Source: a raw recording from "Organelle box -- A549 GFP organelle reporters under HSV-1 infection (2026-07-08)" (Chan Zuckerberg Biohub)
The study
Live A549 human lung adenocarcinoma cells, each well carrying one GFP-tagged organelle marker, were left uninfected or given mCherry-tagged herpes simplex virus 1 at MOI 3 and imaged on a spinning-disk confocal.

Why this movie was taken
It is one of 32 infected fields with this marker (wells B3, C3); 18 uninfected fields (A3, D3) are the control. It was not chosen for what it shows and may be uneventful. Top left: GFP-TOMM70, mitochondrial outer membrane, a maximum projection that may not span the cells' whole depth. Top right: label-free phase reconstructed from brightfield, one plane. Bottom left: the virus's mCherry, which fills infected cells, one plane. Bottom right: Hoechst (DNA), one plane. Seven frames, at 0, 3, 6, 9, 12, 15 and 18 h after virus was added; 0.351 µm per pixel. Fluorescence uses fixed contrast and gamma 0.7, and the brightest parts can saturate. Bleaching, drift and focus are uncorrected. Cells can move, divide or detach unseen between frames. Fields of one well may overlap and are not independent replicates.

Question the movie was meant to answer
Over 18 h after virus is added, what, if anything, changes in the mitochondrial marker, cell shape, viral mCherry signal and nuclei, and when?

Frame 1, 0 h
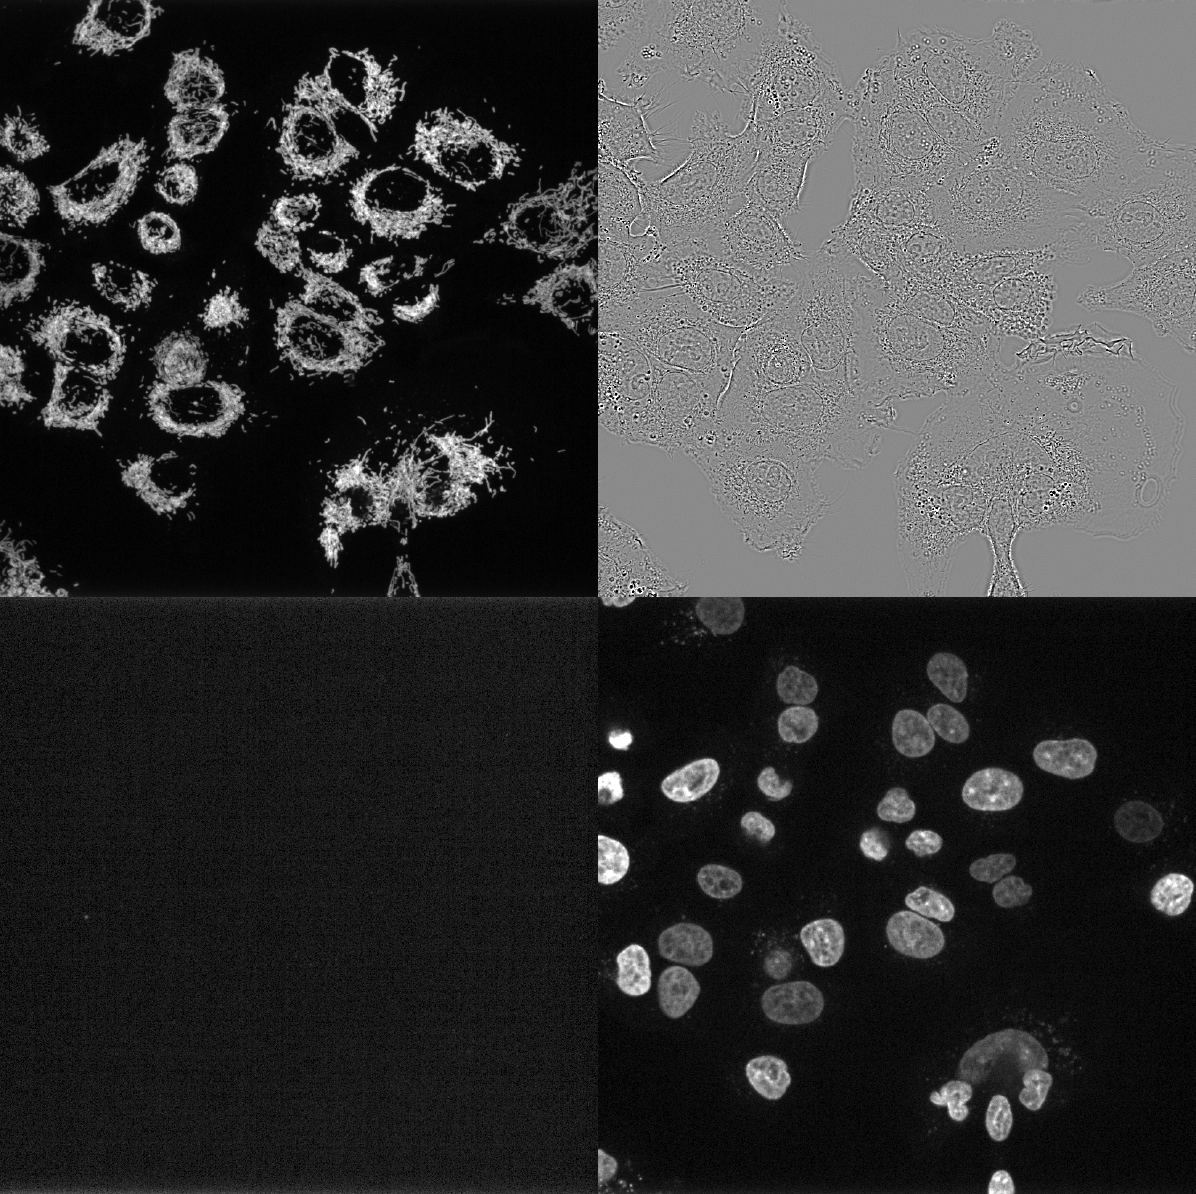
A549 cells, an epithelial line from a lung tumour, are growing here as a spread, patchy sheet, and their mitochondria form a dynamic network that fuses, divides and travels along microtubules. GFP-TOMM70 marks the outer membrane of that network, where TOMM70 acts as a protein-import receptor and, in other work, as a platform for antiviral MAVS signalling. HSV-1 docks at nuclear pores, releases its DNA into the nucleus and takes over transcription there. The experiment therefore asks whether mitochondria, cell shape and nuclei change as virus-encoded mCherry appears.

At 0 h the cells show no sign of viral gene expression, since mCherry is at background everywhere, as expected before the virus has had time to make protein. It cannot tell us which cells have taken up virus. Most mitochondria form dense nests of short rods and threads around the nucleus, thinning toward broad, flat cell margins. Most nuclei are smooth ovals with textured chromatin and, in phase, visible nucleoli. The population is already uneven: a giant crescent-shaped nucleus lies among small lobed ones, probably in a multinucleate or abnormally divided tumour cell, and a few nuclei are compact and bright. These irregularities precede any viral effect and should not later be credited to infection.

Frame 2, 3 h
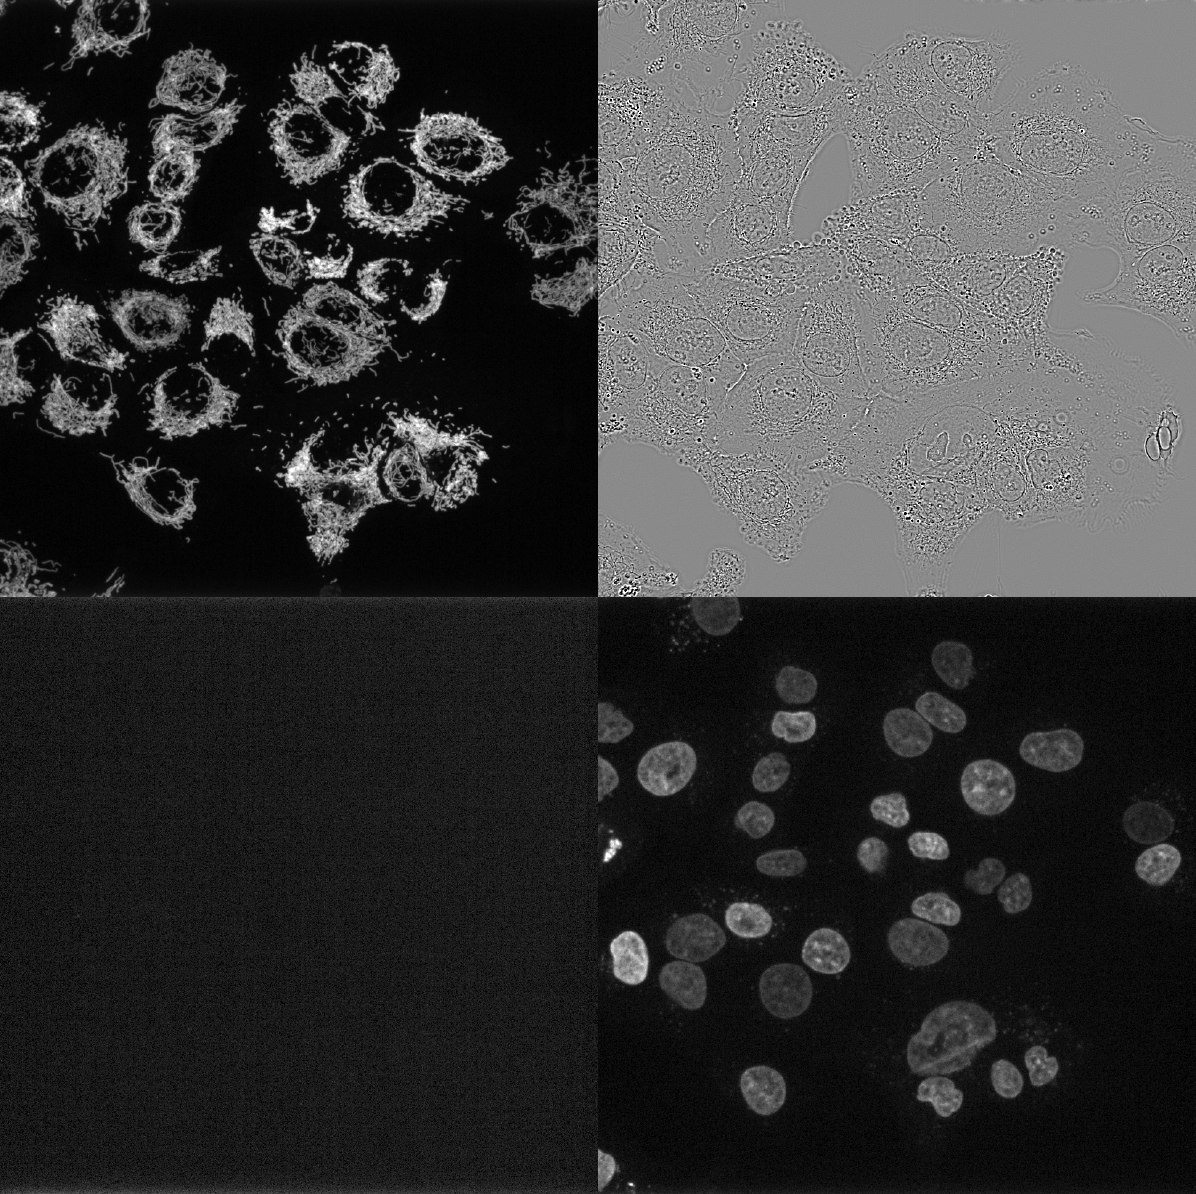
The cells are still in the silent part of infection, or uninfected: mCherry stays at background at 3 h. In other HSV-1 work immediate-early genes are already active by now, but a reporter must also be made and mature, so the silence doesn't rule out entry.

Meanwhile the cells keep moving and spreading. Neighbours shrink the main gap in the sheet by about a quarter and close smaller ones, and the necked cell beside the giant nucleus has probably drawn its body into that cluster. The giant nucleus opens from a crescent to a broad, folded oval, so its earlier shape was partly a reversible deformation.

Mitochondria in many cells now form longer, more separate threads, with no sign of fragmentation. Free thread ends per length fall slightly here and in two other infected fields but in none of three uninfected ones beyond noise, so a small early effect in infected wells is possible, through more fusion or flatter cells. Several nuclei are rounder and Hoechst is generally dimmer. Uninfected nuclei dim nearly as much over the same 3 h, so dye loss or bleaching explains most of that.

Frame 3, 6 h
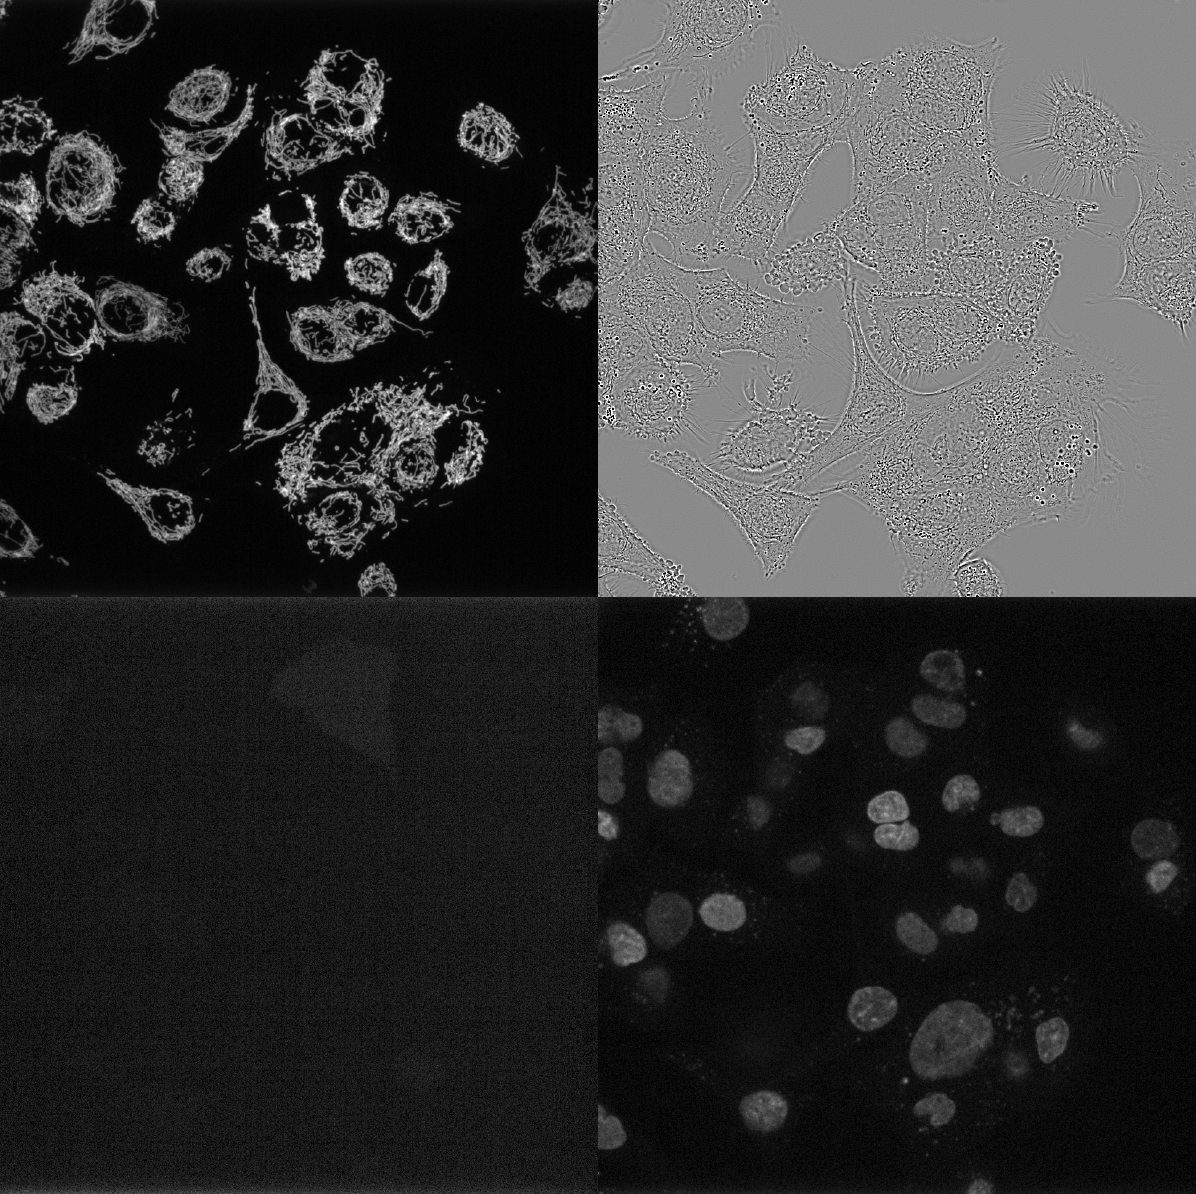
The first cell has begun making detectable viral protein: faint mCherry fills one broad, still-spread cell at the upper edge of the sheet, with at most a trace elsewhere. Infection is therefore probably unsynchronised, though the dim signal says little about which other cells are infected.

The larger change is the start of contraction. Several cells that were flat at 3 h pull in their margins, leaving radiating retraction fibres, and gaps open; others are drawn into long, tapered shapes. Covered area falls from about 76% to 71%, while three uninfected fields keep expanding, so this goes with the infected wells although most contracting cells show no mCherry. Virus below detection is the likeliest reading; in other work ICP0 dismantles microtubules early in infection [PMC2882321]. Mitosis is unlikely for most, which keep interphase-like nuclei.

Mitochondria gather closer to the nucleus in compact cells and line up along the processes as long threads. One contracted cell shows only sparse, short pieces, but its nucleus is barely visible too, so it may have risen out of the imaged depth. Hoechst is now at about 40% of its starting level, against 60-75% in uninfected nuclei. Lifting, blur or early chromatin change could add to bleaching; DNA loss need not be involved.

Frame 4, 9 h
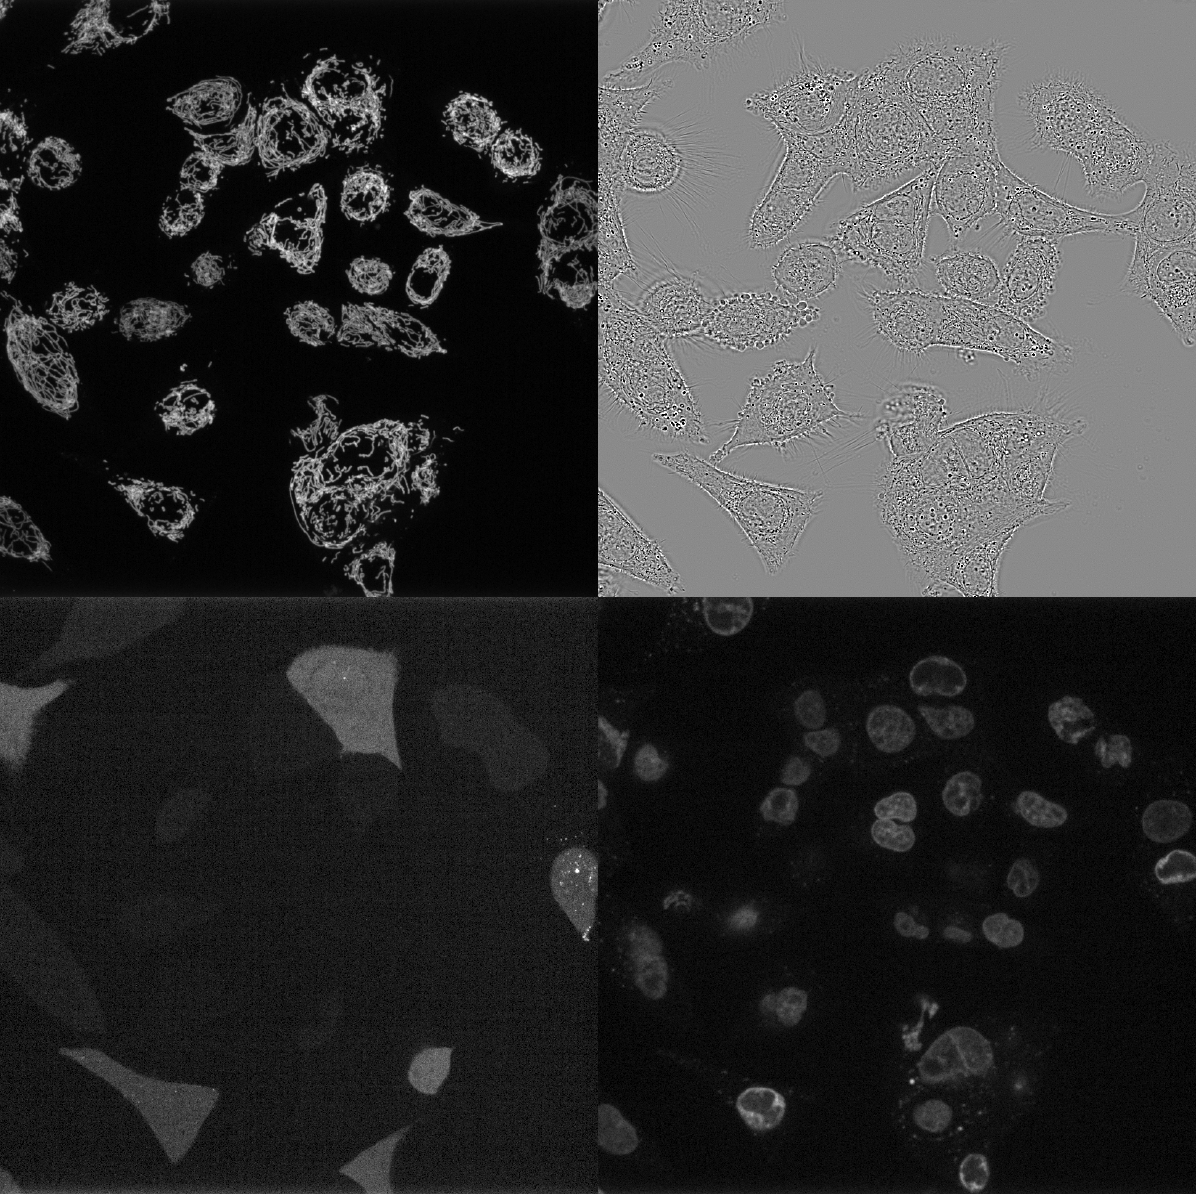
Viral gene expression is now established in a subset of cells, and their nuclei are being reorganised. mCherry has brightened in the first cell and is clear over about 8 of 38 nuclei, including the lower tapered cell, so infection remains unsynchronised. In several mCherry-positive cells, Hoechst now forms a rim around a darker interior. In other HSV-1 work, growing replication compartments push host chromatin outward like this [PMC6832731]; here the compartments themselves are unlabelled.

The sheet loses more ground than in any other interval: covered area drops from about 71% to 61%, while uninfected fields keep filling in. A few cells reverse. The cell with sparse mitochondria at 6 h has respread with a fuller network, supporting lifting, and the spiky cell has respread with two nuclei and two mitochondrial nests, so it may have divided unseen. A cell at the sheet's other side has newly rounded up without clear mCherry. Beside the giant cell, a retracted cell holds condensed, strand-like chromatin, fitting an abnormal mitosis or nuclear breakage.

Mitochondria in the tapered cell have shortened and left its process, and the first mCherry-positive cell also has short pieces. Most weak or negative cells keep long threads, which across the field are at their longest now. Virus-linked fission or loss of microtubule-based transport could explain the shortening, but so could shape change.

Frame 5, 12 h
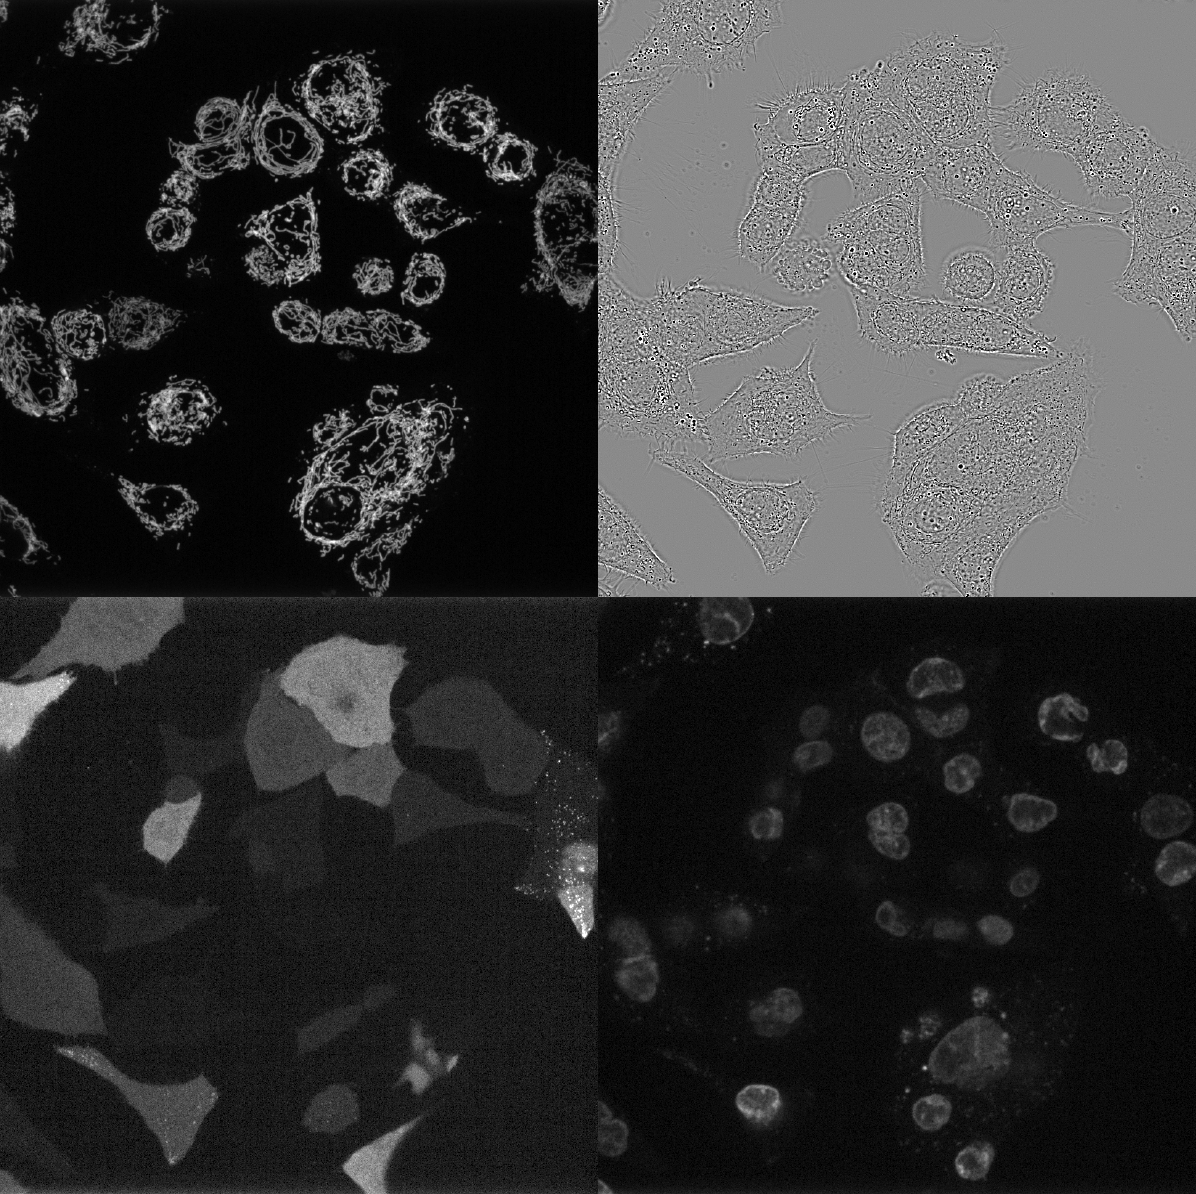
Viral gene expression is spreading through the field: mCherry now marks about 21 of 34 nuclei, at very different levels. Cells faint at 9 h have brightened strongly, including two touching the first positive cell. Delayed expression fits, since onset varies by over 3 h even at similar MOI [PMC5671993]; so does spread. At the sheet's margin, mCherry puncta are scattered over a still-dim cell beside a bright one, perhaps particles or debris being passed on.

In the first cell, two dented nuclei face a zone that excludes mCherry, probably a crowded centrosome-Golgi area. Chromatin now also lies toward the rim in one nucleus of a weak mCherry cell, so reorganisation doesn't simply follow reporter brightness.

Mitochondria respond in two ways. The first cell keeps short pieces, whereas its brightening neighbour coils long threads into a tight ring around the nucleus. Gathering and fragmentation are therefore separable, and reduced outward transport fits the ring better than fission does. The giant cell keeps long threads.

Contraction has levelled off: covered area stays near 61%, with some cells respreading. The rounded cell without clear mCherry is gone, through detachment or movement. The cell with strand-like chromatin now holds several small nuclei and gains mCherry, favouring a failed division over death. Beside the giant cell, a compact mCherry-positive cell is now patchy, perhaps fragmenting or being squeezed.

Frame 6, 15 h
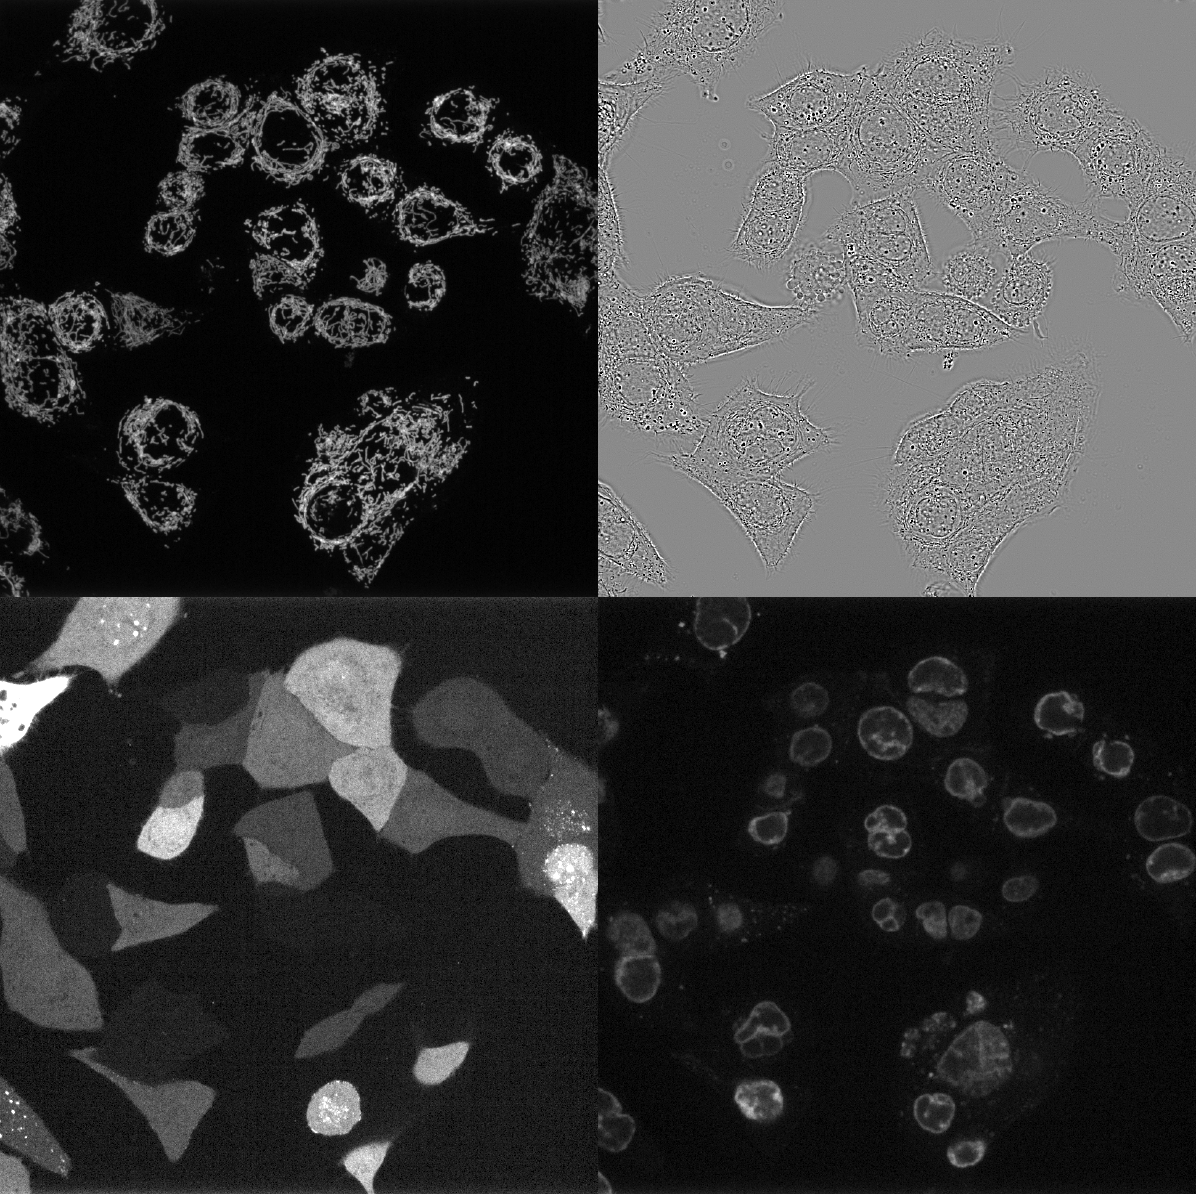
Infection is moving into a later phase: mean mCherry above background more than doubles and marks about 30 of 39 nuclei, yet neighbours with sharp shared borders still differ several-fold. The giant cell remains near background. In three bright cells, mCherry puncta now lie over the nucleus; these might be nuclear accumulations of viral protein, but one plane cannot exclude cytoplasmic bodies above or below it, and other cells carry puncta in the cytoplasm too.

Thin chromatin rims around darker interiors are now common: 14 of 36 measured nuclei score strictly, against 0-3 in each of three uninfected fields, and more show partial rims. Some rimmed nuclei have swollen, one from about 235 square micrometres at 9 h to 310, fitting replication compartments expanding inside. A barely mCherry-positive cell with a lobed nucleus shows rims too, so reporter brightness is a poor clock for nuclear change, though sharper focus may contribute.

Mitochondria tighten into perinuclear rings in that cell and several others, while the giant cell still has some long threads. Most cells stay attached. Two rounded, mCherry-negative cells, one already blebbing at 12 h, are coarse and granular with few visible mitochondria, possibly dying or lifted. The patchy cell beside the giant one is smooth again, so it wasn't fragmenting.

